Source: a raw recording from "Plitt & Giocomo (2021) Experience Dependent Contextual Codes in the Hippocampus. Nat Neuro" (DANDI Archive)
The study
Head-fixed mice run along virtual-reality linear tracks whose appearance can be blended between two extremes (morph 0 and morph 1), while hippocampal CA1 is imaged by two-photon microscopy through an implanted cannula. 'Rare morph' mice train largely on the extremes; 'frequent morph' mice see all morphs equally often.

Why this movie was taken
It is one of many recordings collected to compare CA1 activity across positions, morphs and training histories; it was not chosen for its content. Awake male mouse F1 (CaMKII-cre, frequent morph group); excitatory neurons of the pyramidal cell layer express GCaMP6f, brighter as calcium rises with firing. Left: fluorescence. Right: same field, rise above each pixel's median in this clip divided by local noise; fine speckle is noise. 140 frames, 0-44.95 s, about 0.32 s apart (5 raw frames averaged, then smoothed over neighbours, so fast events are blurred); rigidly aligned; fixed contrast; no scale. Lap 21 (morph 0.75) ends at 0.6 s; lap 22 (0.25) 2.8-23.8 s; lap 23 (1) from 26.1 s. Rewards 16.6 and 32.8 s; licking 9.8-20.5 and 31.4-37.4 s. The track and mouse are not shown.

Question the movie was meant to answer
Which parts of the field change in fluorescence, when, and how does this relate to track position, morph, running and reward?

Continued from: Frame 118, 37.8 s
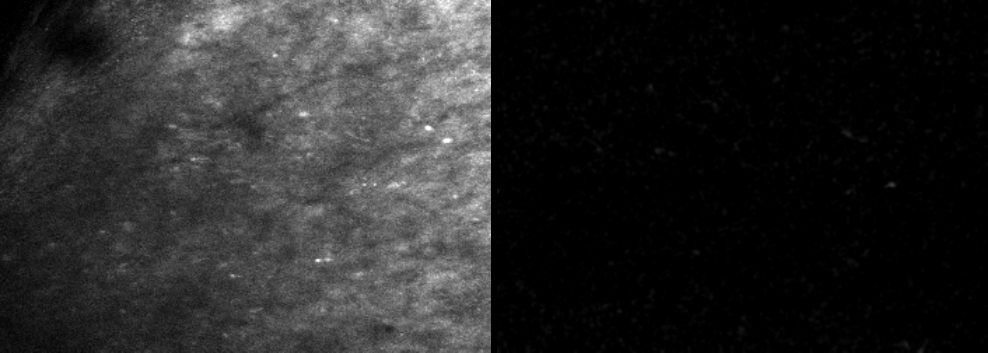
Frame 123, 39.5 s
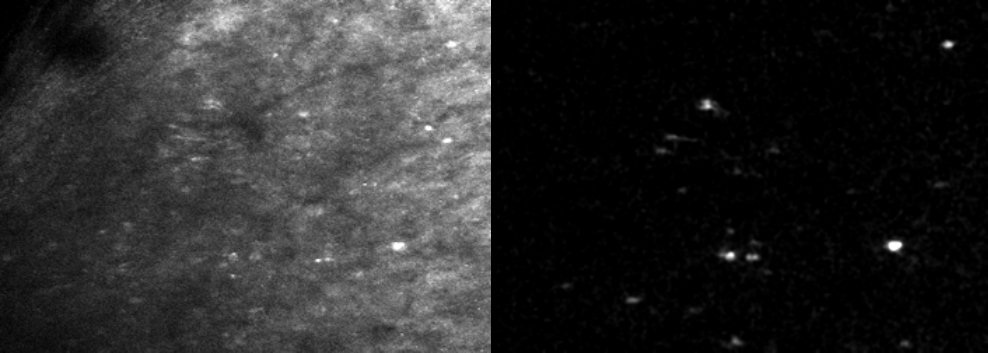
CA1 wakes from its near-silence within about a second, recruiting cells one after another rather than in a single burst. A curved upper source, probably a dendrite or an elongated soma with its process, is faint at 38.2 s and strong by 38.5-38.8 s. It is the curved process that rose just after lap 22's reward, about 100 cm further along the track, so neither one position nor reward explains its firing. Its tail then dims as its other end becomes rounder, either because the thin process clears calcium faster or because an overlapping neighbour takes over.

A lower-right soma and an upper-right soma both emerge at 38.5 s and climb steeply by 38.8 s. The first, which also fired on the approach to lap 22's reward, stays very bright to 39.5 s, suggesting continued spiking, while the second wanes, as after a brief burst. Lower mid-field sources join from 38.8 s and strengthen, with weaker column cells nearby.

The mouse is recorded at 265 cm at 38 s and 316 cm at 40 s, averaging about 36 cm/s, so resumed running probably restores drive to place cells and explains this staggered return. Re-recruitment follows the end of licking here as in lap 22, but later and less synchronously.

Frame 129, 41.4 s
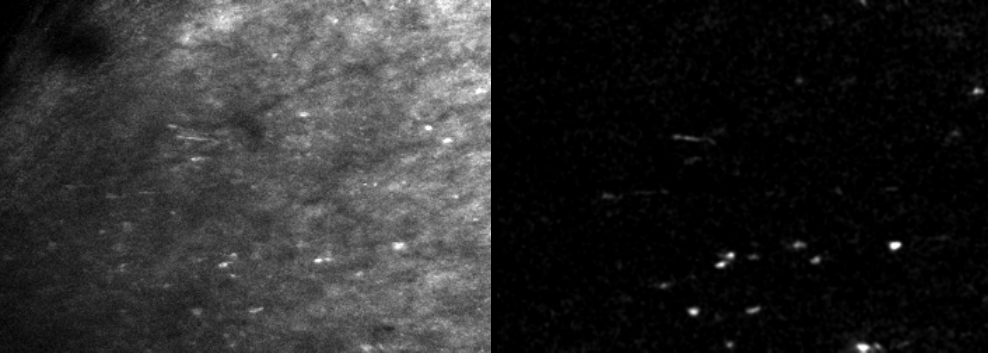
CA1 now runs as a staggered relay, with no licking or reward to drive it, while the mouse runs through the last part of lap 23 (316 cm at 40 s, 379 cm at 42 s). The curved upper source and the upper-right soma fade by about 40.1 s, so their post-pause firing was brief. The lower-right soma stays very bright throughout, nearly three seconds in all, which outlasts GCaMP6f decay and implies sustained spiking.

In the lower mid-field, a cell touching the first soma emerges by 40.1 s and matches or exceeds it by 41.4 s, while the soma to their right peaks near 40.4-40.7 s and wanes. Below them, a compact soma is strong by 40.4 s and an elongated cell follows. A bottom-edge soma climbs steeply at 41.1 s, and two more mid-field cells and a thin column process, probably a dendrite, strengthen by 41.4 s.

These spread-out onsets during movement fit successive place fields better than one ripple, though time since drinking or running speed could also order them.

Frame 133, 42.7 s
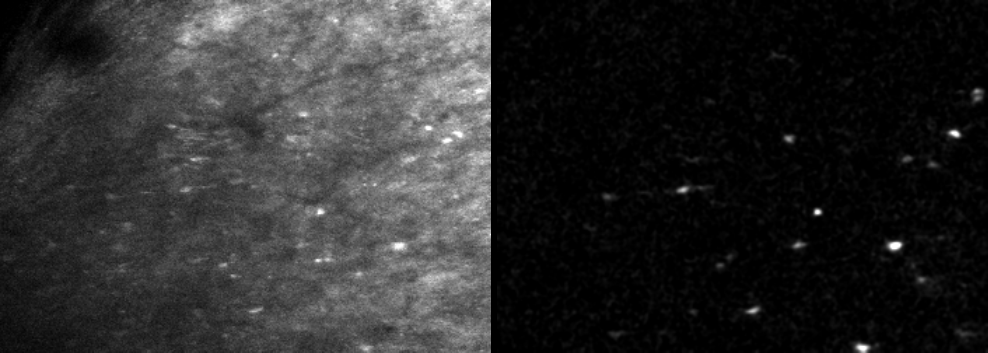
CA1 keeps its relay going through late lap 23, with fading lower cells replaced by new ones higher up and toward the right edge. The touching lower mid-field pair, the soma to their right and the compact soma below them all dim from 41.7 s, probably as firing stops and calcium clears. The compact mid-field source, barely visible at 41.7 s, is clear by 42.0 s and then very bright; an upper-right soma climbs over the same interval.

In the column, a left-side cell and its thin process brighten at 41.7 s. As they wane, a second elongated cell lying in line with that process emerges at 42.4 s and is strong by 42.7 s, with a process of its own. Their separate peaks favour two neurons with aligned dendrites.

The lower-right soma, which sags near 42.0 s and recovers by 42.7 s, and the bottom-edge soma outlast these handovers, implying renewed or sustained spiking, perhaps in broader place fields. The compact source now fires near 380 cm, close to where it fired after lap 22's reward, but without reward. It has also fired early in this lap and at this lap's reward site, so neither one position nor reward accounts for it; a cell with several fields could.

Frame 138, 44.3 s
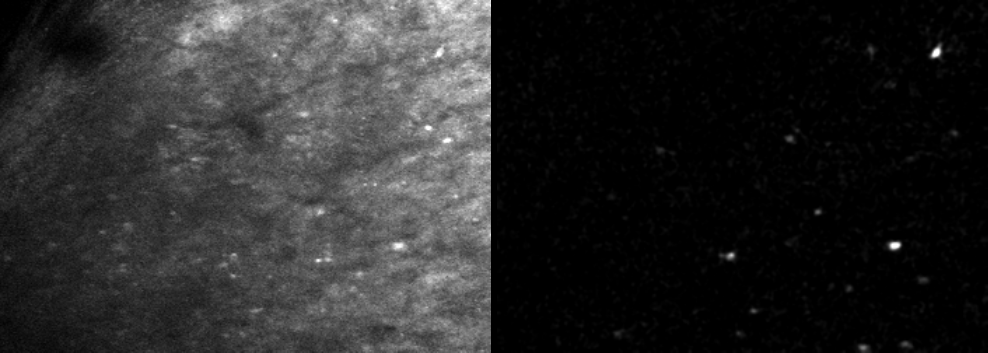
CA1 narrows toward a smaller active set in late lap 23, losing most of the previous relay while recruiting a few new cells at staggered times. The column cell and its process are almost gone by 43.3 s, and the compact mid-field source and the upper-right soma decline more gradually, as expected when firing stops or slows and calcium clears. The upper mid-field soma instead strengthens to 43.3-43.7 s, then fades; it is one of the two that were active as lap 21 ended.

A soma near the upper-right corner is faint at 43.7 s, clear by 44.0 s and dominant by 44.3 s. Such a steep climb suggests repeated spikes or a burst. It is the same neuron that fired just after lap 21's end, and it now fires beyond about 400 cm, near the track's end again. It stayed silent through the end of lap 22, so an end-of-track code present in some laps, or differing with morph, is possible, but three laps cannot tell. In the lower mid-field, one of the earlier touching pair rekindles by 44.0 s.

The lower-right soma stays bright for a sixth second, long after its early companions faded, so a broad field or a state such as running could drive it.

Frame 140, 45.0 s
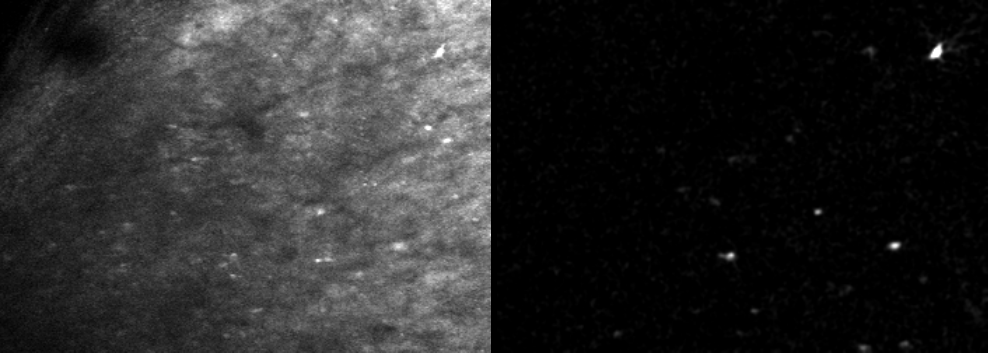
CA1 ends the clip with one neuron firing strongly as most of the remaining set wanes. The soma near the upper-right corner keeps brightening, and by 44.6 s calcium is visible in several fine processes branching from it; these are clearer still at 45.0 s. This is probably continued bursting, with back-propagating spikes opening calcium channels in the proximal dendrites. The processes become visible only after the soma is already bright, but their weaker signal may simply have needed longer to clear the noise, so this is not evidence of spread along the dendrite.

The lower-right soma dims again after more than six seconds but is still well above baseline, as if its firing is slowing, so its drive is not constant. The mouse is still moving late in the lap, at about 16 cm/s over 42-44 s, which favours a broad place field over a simple running signal. The cell rekindled in the lower mid-field holds, and the compact mid-field source recovers slightly, perhaps through renewed spikes. With no licking or reward, this turnover still fits advancing position, but it cannot be separated from elapsed time.

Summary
CA1 pyramidal cells take turns firing. GCaMP6f reports each bout as calcium rising in a soma, sometimes with its processes, then clearing. From none to about twenty sources were active at once, and membership turned over within seconds. Around lap 22's start (2.8 s) one group gave way to another. Staggered recruitment followed, with a weak, nearly shared event at 8.4 s, and continued through lick onset (9.8 s). Several cells rose before reward (16.6 s), and a few persisted to about 19 s while the mouse stood still. Many of the cells active around reward were lit again at 21.0 s. Activity thinned as lap 22 ended, rebuilt around lap 23's start (26.1 s), and partly changed as licking began (31.4 s). After the second reward (32.8 s) it dwindled to near-silence by 37.8 s, then restarted within a second as another relay that lasted to the end. Most cells fired briefly; a few, such as the far-left cell of lap 22 and the lower-right soma of lap 23, stayed bright for six seconds or more. Running-gated place fields explain part of this, but several cells fired again at unrelated positions.

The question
Partly answered. Where and when is clear: scattered somata and processes change at staggered times while most of the field stays near baseline (8.4, 17.5, 45.0 s). Touching neighbours switching in opposite directions (3.9 and 28.5 s) argue against tissue shift. Reward and licking show no consistent population-wide burst: many rises precede reward (16.2 s). Running matters: the recorded stop at 259 cm brings near-silence (37.8 s) and resumed running brings the restart (38.5–39.5 s). Position is supported for two cells that fired at overlapping positions in both laps (3.9–6.8 and 29.8–32.0 s), and an end-of-track soma returned in lap 23 (1.3 and 44.3 s). Against this, lap 22's start cells were silent at lap 23's start, and the compact mid-field source fired at several places (11.6, 17.5, 28.5, 34.0 and 42.7 s). A curved process followed both rewards by 1.5–1.8 s at different positions (18.1 and 34.6 s), a hint of reward-relative coding. Morph effects are not answered: one complete lap and one incomplete lap at different morphs cannot separate remapping from lap-to-lap variability.

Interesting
First, CA1 fell nearly silent during the stop at lap 23's reward (37.8 s), but a few cells kept firing through lap 22's stop and many returned as it ended (21.0 s). In another session of this mouse, activity also fell to one or two sources during a stop and returned around its end; three other mice showed weaker dips. The burst at 21.0 s could be awake reactivation or running past the same place. I am confident of the contrast, unsure of the burst's cause. Finer speed traces, hippocampal field potentials and many laps would test it.

Second, nearly half of the active sources are elongated, and most of these lie within 20° of one direction (12.0, 17.5, 42.7 s); elongation is less common in the other three mice examined. Apical dendrites usually run across the layer, so the plane may cut it obliquely or include stratum oriens, where basal dendrites spread. Confident of the alignment, unsure of its origin; a z-stack, also scanned at a rotated angle to exclude scan effects, would test it.

Third, a few compact spots stay bright throughout, with little rise above baseline, even at 37.8 s. They could be overexpressing or unhealthy cells, tonically high calcium, or autofluorescence. I am confident they are steady, not why. Imaging at a calcium-insensitive wavelength, nuclear-filling checks and later histology could separate these.

